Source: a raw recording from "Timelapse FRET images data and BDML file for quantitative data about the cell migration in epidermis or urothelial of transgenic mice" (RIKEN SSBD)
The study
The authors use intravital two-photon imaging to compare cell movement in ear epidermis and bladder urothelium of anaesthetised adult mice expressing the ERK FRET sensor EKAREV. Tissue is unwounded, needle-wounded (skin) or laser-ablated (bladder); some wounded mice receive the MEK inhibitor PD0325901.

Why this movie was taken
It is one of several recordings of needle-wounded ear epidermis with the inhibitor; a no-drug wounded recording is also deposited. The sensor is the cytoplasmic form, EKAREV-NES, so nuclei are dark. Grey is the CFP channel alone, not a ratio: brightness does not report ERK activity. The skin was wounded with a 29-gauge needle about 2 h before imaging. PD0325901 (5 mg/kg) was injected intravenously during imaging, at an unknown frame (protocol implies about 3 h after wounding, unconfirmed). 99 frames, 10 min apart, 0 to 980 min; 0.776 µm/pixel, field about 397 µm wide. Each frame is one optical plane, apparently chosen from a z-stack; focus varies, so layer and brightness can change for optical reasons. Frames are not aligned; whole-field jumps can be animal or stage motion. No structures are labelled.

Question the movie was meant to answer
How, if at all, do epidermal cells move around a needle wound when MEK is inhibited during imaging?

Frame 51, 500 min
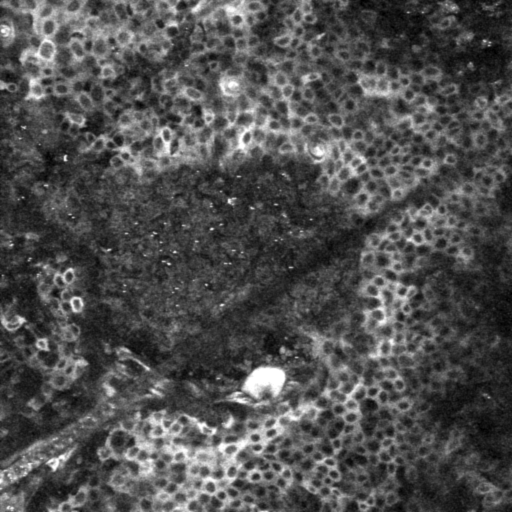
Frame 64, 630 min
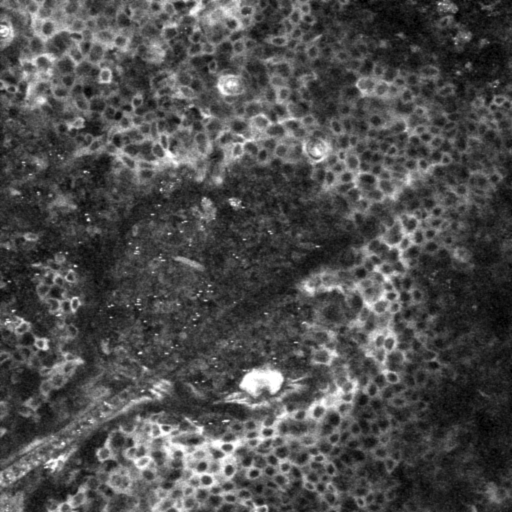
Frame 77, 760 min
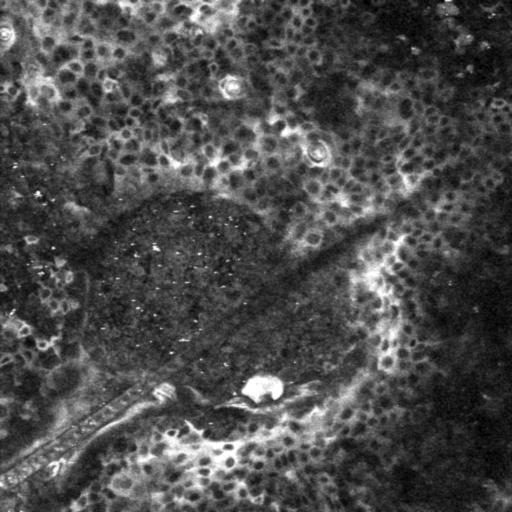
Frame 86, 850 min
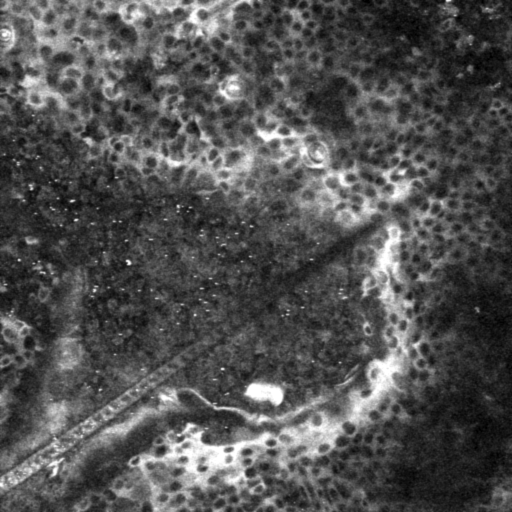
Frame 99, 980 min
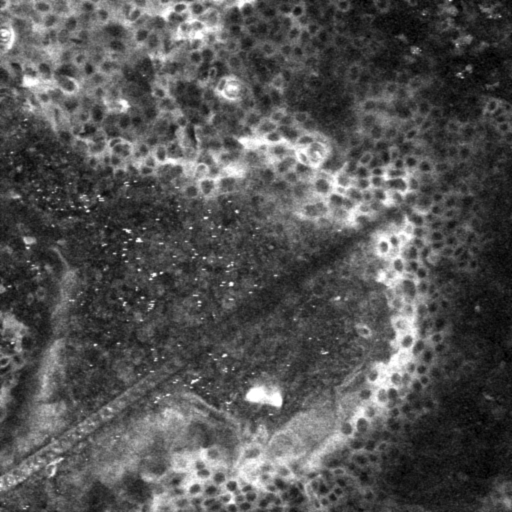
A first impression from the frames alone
Order of layers across the rim suggests a sloping lip or crater, so the open gap may hide a deeper front. Seen: moving inward on the right, the plane shows a dark field, then small closely packed nuclei, then larger, more widely spaced nuclei in sensor-bright cells, then the gap. Cells keep flowing inward while the border does not advance, and the hair is resolved across the gap. Established: small packed cells are typically basal and larger ones suprabasal. Inference: the outer epidermis lies above this plane and the rim dips through it, so cells may be moving down a slope beneath the plane, or the rim is a thickened lip. The gap in the last frames would then not measure closure.

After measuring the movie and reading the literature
Wound rim is probably sliced obliquely
In one drug-treated mouse ear wound, the image slice seems to cut through a tilted or thickened rim (small cells outside, somewhat larger cells inside, then in one place a sheet without nuclei), so the dark hole in the picture may not show how much of the wound is really open.

What this needs and cannot have comes first. One optical plane has no depth, so whether the rim slopes, which way it dips and whether a front lies beneath it are untested. The evidence is one rim of one animal.

The epidermis is stacked: small crowded basal cells below, larger cells above, a dead nucleus-free sheet on top. A level slice through a flat sheet shows one layer. In the last 3.7 hours the right rim shows, moving inward, a dark field, small packed nuclei, larger nuclei in bright cells and then the gap. In one place, lower right, a nucleus-free sheet precedes the gap. That order is what an oblique cut would give.

Measurement supports it in part. Ridge nuclei are larger than those 10-30 um outside in 7 of 8 late frames (median +0.82 um), and the sign holds at three detection thresholds. But a smaller difference is already present early (6 of 9 frames, median +0.31 um), so it is not purely late. Spacing is wider at the ridge, but once the empty gap side is excluded the result depends on threshold (8 of 8, 6 of 8, 3 of 6 frames). The lower-right sector, where the order looks clearest, had too few detected nuclei to test.

The motion is firmer. After the refocus at frame 86, tissue flows inward at about 4.4 um/h farther out and is nearly still at the ridge, while the border retreats 9-13 um in 3 of 4 right-hand sectors. Cells must leave the plane, pile up or be lost. Followed nuclei do not enlarge on the way, which speaks against edge cells simply growing.

The no-drug wound shows why this matters: it has a similar crescent of large nuclei, yet small nuclei fill the space inside it. A large-cell crescent need not be the front. Here no small nuclei are seen inside; they may be deeper or absent.

Could data handling have produced it? Partly. Each frame is a plane picked from a stack, so plane choice can create or shift a layered order wherever tissue is not level. The refocus at frames 85-86 moves the border by under 1.3 um, so that step alone does not explain the retreat; slow plane drift is not excluded. Smoothing and fixed contrast do not create the order, though saturation hides nuclei.

The full sequence appears in 0 of 3 other movies, so nothing ties it to MEK inhibition. The nearest paper opened, PMC7723264, already separates small moving basal cells from large static cells above. The likely source paper could not be read. What remains is mainly a caution about measuring closure in one plane.

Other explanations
1. Heaped, thickened lip over a flat bed with no hidden front (about 35% as the exact form, inside the 70%). For: inward flow stops at the ridge, so cells must leave the plane, pile up or be lost. Against: one plane cannot separate it from a dipping sheet.
2. Flat rim whose edge cells are larger or differentiating (15%). For: a small size difference exists early too. Against: followed nuclei did not grow (median change 0.0 um, p=0.14, frames 64-80; -0.6 um, p=0.09, frames 77-99), and this does not explain the dark outer field and nucleus-free sheet together.
3. Choice of plane or refocus as the full cause (10%). For: the authors' plane selection could drift through a fixed oblique rim; a refocus occurs at frames 85-86. Against: border steps at the refocus are under 1.3 um and retreat is earlier in 3 of 4 sectors. Band width changes are inconsistent between sectors, so they do not decide.
4. Detection or brightness bias (5-10%). For: missed nuclei in saturated bright cytoplasm inflate spacing, and spacing results change with threshold. Against: the size difference keeps its sign at 3 of 3 thresholds.

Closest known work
PMC7723264 (opened in part), the nearest: scratch wounds in mouse back skin in vivo. Same: small basal versus large suprabasal cells; small basal cells move into the wound beneath static suprabasal cells. Differs: layers separated in depth, no inhibitor, no sloped rim in the passages read; cell size within a layer did not change with distance from the wound. Left as new: only that one MEKi ear rim shows a layered order in one plane.
PMC6387119 (opened in part): review of the likely source work; no rim geometry in the passage read.
PMC4337632 (opened in part): ERK waves in wounded mouse skin, basal and suprabasal planes shown separately; the wound movie is a projection of five z planes. No rim slope in passages read.
PMC5112504 (opened in part): bladder ERK imaging; only reference matches returned.
Thickened wound margins are textbook knowledge; no paper was opened for that.

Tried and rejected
Nuclear sizing by blob scale at low threshold and the first size profile over all detections picked up noise in the dark field; a check still gave negative size-distance correlations in 8 of 8 frames (rho -0.07 to -0.46; 7 of 8 with p<0.05, not independent). Automatic gap masks gave weak results in all movies, rho -0.50 to +0.08 in late main frames, and leaked at frame 99. Texture extent did not separate the band. Drift correction by chained correlation or a supposed follicle landmark was rejected because both followed moving tissue, so a check velocities are qualitative only. Outward-only spacing was not robust and lower-right sector sizing yielded no usable frames. Growth of followed nuclei: none.

